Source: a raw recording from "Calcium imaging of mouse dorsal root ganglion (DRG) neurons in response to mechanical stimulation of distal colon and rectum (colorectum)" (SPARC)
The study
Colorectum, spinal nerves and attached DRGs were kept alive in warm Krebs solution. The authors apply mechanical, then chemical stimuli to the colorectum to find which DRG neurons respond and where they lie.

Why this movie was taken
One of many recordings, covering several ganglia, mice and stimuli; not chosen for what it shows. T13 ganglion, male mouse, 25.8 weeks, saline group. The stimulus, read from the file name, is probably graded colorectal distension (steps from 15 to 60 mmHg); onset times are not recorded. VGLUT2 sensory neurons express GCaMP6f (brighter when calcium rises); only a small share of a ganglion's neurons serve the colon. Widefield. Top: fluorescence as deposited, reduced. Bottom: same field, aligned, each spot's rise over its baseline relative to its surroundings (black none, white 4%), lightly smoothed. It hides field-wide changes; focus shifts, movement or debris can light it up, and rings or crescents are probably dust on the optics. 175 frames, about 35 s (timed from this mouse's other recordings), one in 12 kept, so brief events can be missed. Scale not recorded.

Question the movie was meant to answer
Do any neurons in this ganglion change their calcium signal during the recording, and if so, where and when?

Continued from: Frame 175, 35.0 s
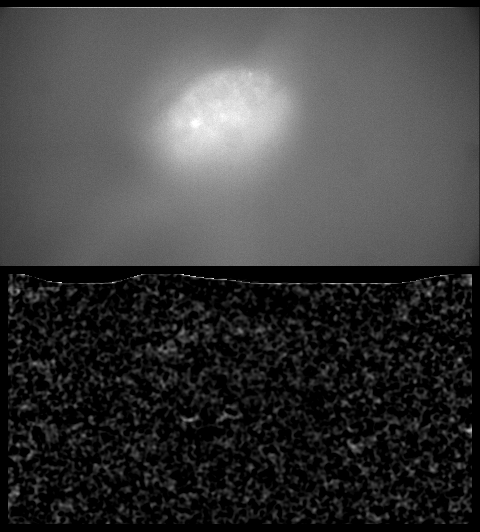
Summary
This T13 ganglion contains sensory neurons, a few of which may carry colonic stretch signals to the spinal cord. When their spikes reach the soma, voltage-gated channels admit calcium and GCaMP6f brightens; pumps and buffers then restore rest.

One compact, soma-sized source just inside the upper left margin behaved like an intermittently firing neuron. Its calcium was high from 0 to about 2.4 s, dipped to a third to a half of that at 3.2–3.4 s, recovered from 3.6 s and was fully back by 4.6 s. From 6 s it fell with a time constant of about 1 s, reaching rest by 8–9 s, and it stayed there to the end.

No group was recruited. The brightest resting soma, a different cell, never clearly rose. The tissue was displaced four times for almost 5 s, at about 4.8, 11.2, 17.6 and 24.2 s, by growing amounts and with partial returns between. Later patches changed in step with these moves. They include three soma-sized ones at 24.3–28.8 s, which are probably dust, and specks by the upper left margin, which lie outside the ganglion.

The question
Yes, for one neuron, just inside the upper left margin, with activity only before about 8 s. The dip and recovery between 2.4 and 4.6 s are the strongest evidence, because the tissue was still. The same soma is the main active source in two other recordings of this ganglion, both with mucosal flow, which supports its being a real neuron.

It probably did not respond to distension. Onset times are not recorded, but another distension recording of this ganglion shows the same four displacements at the same times, and a neuron in an L6 ganglion of another mouse responds in four blocks at about those times. Earlier work by this method used steps of 15, 30, 45 and 60 mmHg for 5 s each (PMC6513768). On that inferred timing the neuron fired before the first step, fell silent during it and ignored the rest. Movement, noise, out-of-focus cells and sparse sampling could still hide weak or brief responses.

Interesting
1. The neuron paused for about a second, fired again, then stayed silent for over 25 s. It also fired at about 19–25 s in one flow recording and from about 33 s in the other, but not in the second distension recording. This looks like irregular ongoing firing, with its peripheral target unknown; I am confident of the activity, less so of the cause. Test: longer, full-rate recordings without stimulus, before and after cutting the peripheral nerve or silencing colonic endings.

2. Its signal fell during the first probable pressure step. Chance is the simplest explanation; suppression by distension is possible, and one trial cannot separate them. Test: repeat a single step while the cell is firing, with logged pressure.

3. The brightest soma stayed bright without clearly rising. High GCaMP expression, raised resting calcium or damage could explain this; confidence in any one is low. Test: a calcium-independent reference fluorophore, a viability dye, and brief nerve stimulation or potassium depolarization.

